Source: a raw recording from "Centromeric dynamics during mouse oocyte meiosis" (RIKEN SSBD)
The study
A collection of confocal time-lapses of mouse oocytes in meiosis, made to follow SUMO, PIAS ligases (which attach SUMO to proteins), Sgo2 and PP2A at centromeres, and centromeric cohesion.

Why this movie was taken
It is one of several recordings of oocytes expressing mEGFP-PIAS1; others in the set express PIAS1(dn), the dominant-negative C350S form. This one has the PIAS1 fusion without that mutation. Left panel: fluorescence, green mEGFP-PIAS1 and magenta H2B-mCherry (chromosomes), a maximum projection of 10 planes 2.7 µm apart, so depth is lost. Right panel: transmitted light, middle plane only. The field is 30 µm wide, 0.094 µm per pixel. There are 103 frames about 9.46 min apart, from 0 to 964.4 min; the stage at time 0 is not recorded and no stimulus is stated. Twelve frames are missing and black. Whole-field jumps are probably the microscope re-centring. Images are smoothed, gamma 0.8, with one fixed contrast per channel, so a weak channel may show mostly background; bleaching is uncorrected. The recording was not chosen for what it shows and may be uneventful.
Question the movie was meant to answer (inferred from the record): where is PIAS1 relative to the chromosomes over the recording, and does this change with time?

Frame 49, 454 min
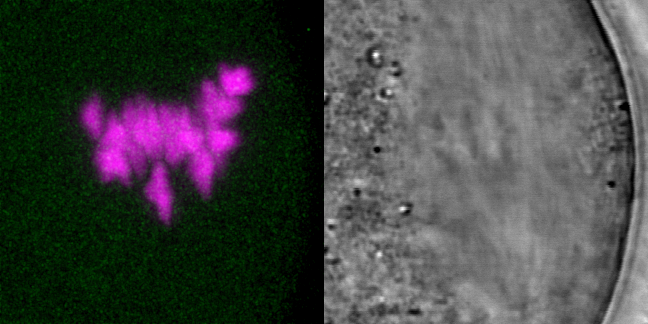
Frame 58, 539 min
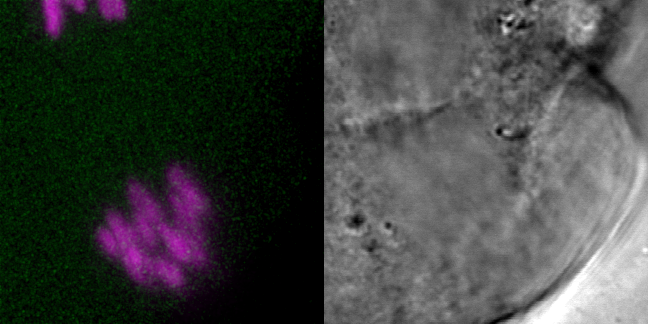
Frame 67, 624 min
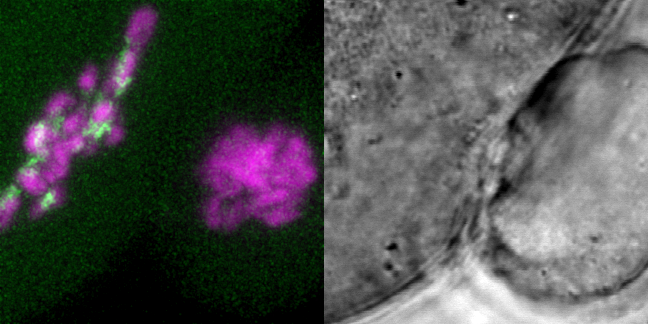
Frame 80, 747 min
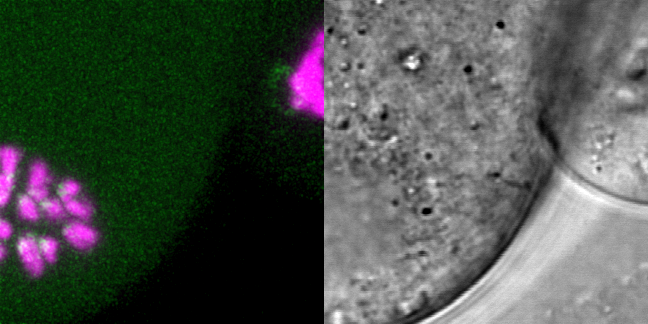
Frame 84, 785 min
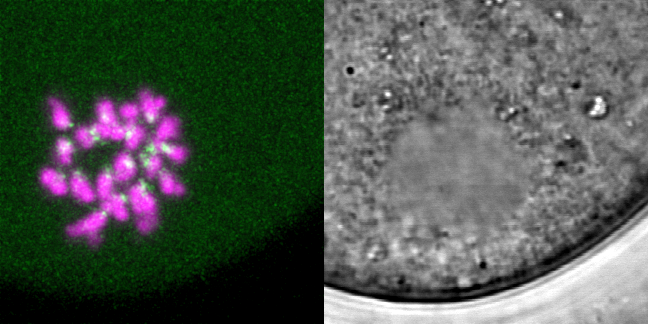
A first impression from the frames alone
After anaphase I, the oocyte's chromosomes gain PIAS1 foci but the polar-body set does not. Seen: both sets carry a similar weak mEGFP-PIAS1 coat at 548 min. Foci appear on the retained set from 577-586 min and peak near 605 min. The polar-body chromatin shows none at 605-624 min, and at 624 min its PIAS1 signal is less than half as strong although H2B brightness is similar. Inference: sister products of one division differ in what their chromosomes can recruit, so loading may need a cell-cycle state, a cofactor or a supply of PIAS1 that the polar body lacks. The polar-body cytoplasm also looks poorer in mEGFP-PIAS1 than the oocyte, so simple supply is a serious alternative.

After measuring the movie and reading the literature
PIAS1 spots return on egg, not polar-body, chromosomes
In 3 of 3 mouse eggs filmed through the first division, bright PIAS1 spots formed on the chromosomes kept by the egg but not, at the same time, on those in the polar body; focus was good enough to be sure in only two, and the cause is untested.

When a mouse oocyte completes meiosis I, one chromosome set stays in the egg and its partner enters the polar body. In L9 both leave anaphase with a similar thin coat of mEGFP-PIAS1 (excess 13.7 and 16.2 at 548 min). From about 586 min the egg's set gathers bright foci, peaking near 605 min; the polar-body set keeps only a faint coat. At 605-624 min the counts are 15-20 foci against 0.

Limits come first. I had maximum projections only, and at that peak the L9 polar-body set is partly out of focus: thinned egg foci blurred by 5 px would be missed. Projection and defocus could therefore produce part of this. Two well-focused comparisons remain. In L9 f69-71 chromatin sharpness is nearly equal and foci are 3-6 against 0. In L4 f64-65 the polar-body chromosomes are sharp beside a bright midbody and foci are 14 and 5 against 0, while the egg pattern thinned to polar-body level still gives 15 and 5. L16 agrees in number, but its polar-body set is blurred and at the image edge. So the contrast appears in 3 of 3 dividing PIAS1 oocytes and is free of a focus problem in 2.

Results against: in L4 it is gone by f67 (3 against 2, coat per cytoplasm 0.58 and 0.52), and faint sub-threshold puncta may exist on the polar-body set. The polar-body coat does not vanish; per H2B it returns towards the metaphase level.

Supply is the main rival. The polar body is poorer in the fusion in all three, at 0.38-0.83 of the egg. Simple proportion does not account for L4 f64-65 or L9 f69-70, since counts and coat are already divided by local cytoplasm. A steep threshold, or lack of freshly made protein behind the midbody cap (PMC10654508), is not excluded. Undivided L5 has much cytoplasmic PIAS1 and no foci, so level alone is not enough. In 2 of 2 catalytic-mutant movies the egg set shows no foci, with expression uncalibrated.

Seen: a brief difference in PIAS1 foci between the two sets. Inferred: a compartment state that permits loading. Untested: which factor, whether foci are centromeric, any effect on cohesion.

The gain on egg chromosomes is probably the source's own result (Ding et al. 2018, not readable here; known through PMC12436617). What I did not find in print is the polar-body comparison, which the source may still contain. Raw stacks, endogenous PIAS1 and SUMO2/3 with a centromere marker, and symmetrically dividing oocytes would decide it.

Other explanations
1. Supply with steep, more than proportional, loading, including lack of newly made fusion in the polar body: about 30%. For: PB cytoplasm is about 0.57-0.74 (L9), 0.38-0.46 (L4) and 0.70-0.83 (L16) of the egg's; egg cytoplasm rises during the movies; PMC10654508 reports a midbody cap bounding translation. Against: simple proportion fails in L4 f64-65 and L9 f69-70. L16 is the strongest case numerically (5.6-9.4-fold difference in excess) but is blurred. A threshold is not excluded.
2. Depth or focus: about 15%. For: PB less sharp in L9 f64-68 and in L16 f66-72; heavy blur erases thinned foci. Against: L4 f64-65 (sharpness 0.0227/0.0189, 0.0209/0.0221; bright midbody beside it) and L9 f69-71.
3. PB foci delayed or weak rather than absent: about 5%. L4 PB has sub-threshold puncta at 1.16-1.18 against ring maxima of 0.61-0.89, and 2 peaks at f67. L9 PB shows none on chromatin to f77 by eye.
4. Display scaling, bleaching or saturation: negligible; both sets share each frame and contrast. Saturated egg foci would only understate the gap.

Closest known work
Nearest opened: PMC12436617 (passages read) cites SUMO/PIAS-dependent cohesin maintenance after anaphase I in mouse oocytes; same stage and pathway, no PIAS comparison with the polar body in those passages. Left as new: the egg versus polar-body difference in PIAS1 foci.
PMC9194678 (opened, passages): SUMO2/3 and PML around metaphase II chromosomes in fixed eggs; no egg versus polar-body comparison in the passages.
PMC10654508 (opened, passages): midbody cap bounds nascent translation between egg and polar body; a mechanism for rival 1, no SUMO passage returned.
Ding et al. 2018 (no PMC id found, not opened): the likely source; polar-body content unknown.
PMC8629431 (abstract in a check only): co-orientation and cohesin protection depend on the spindle-chromosome complex, not cytoplasm; a different property.
PMC4268692 (abstract in a check only): C. elegans chromatin SUMO conjugates fall at anaphase; different organism and timing.

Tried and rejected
Withdrawn after re-checking: 'the PB set loses most of its coat' (per H2B it only falls back towards the metaphase level); L16 as proof against supply (its PB is blurred).
Lower-threshold focus counts (0.5x cytoplasm) were not used because they find 31 peaks at metaphase f57; by those counts L4 PB chromatin has as many or more small peaks per area than the egg set (3.55 vs 2.21 per 1000 px at f64), though the midbody and noisier PB pixels contribute.
p95/ring ratios in L4 are sometimes higher in PB fragments than in the egg; some rings leave the thin polar body. First L4 PB values included the midbody and were redone.
L16 f62: one set already has more foci than the other (1/4 in a check), with equal cytoplasm and sharpness. Which set becomes the polar body could not be followed through f63-65, so it is not used.
Absolute levels were not compared between movies (separate contrasts). PB chromosome scattering in L4 was not read as cohesion loss. Searches for egg versus polar-body differences in PIAS or SUMO found none.

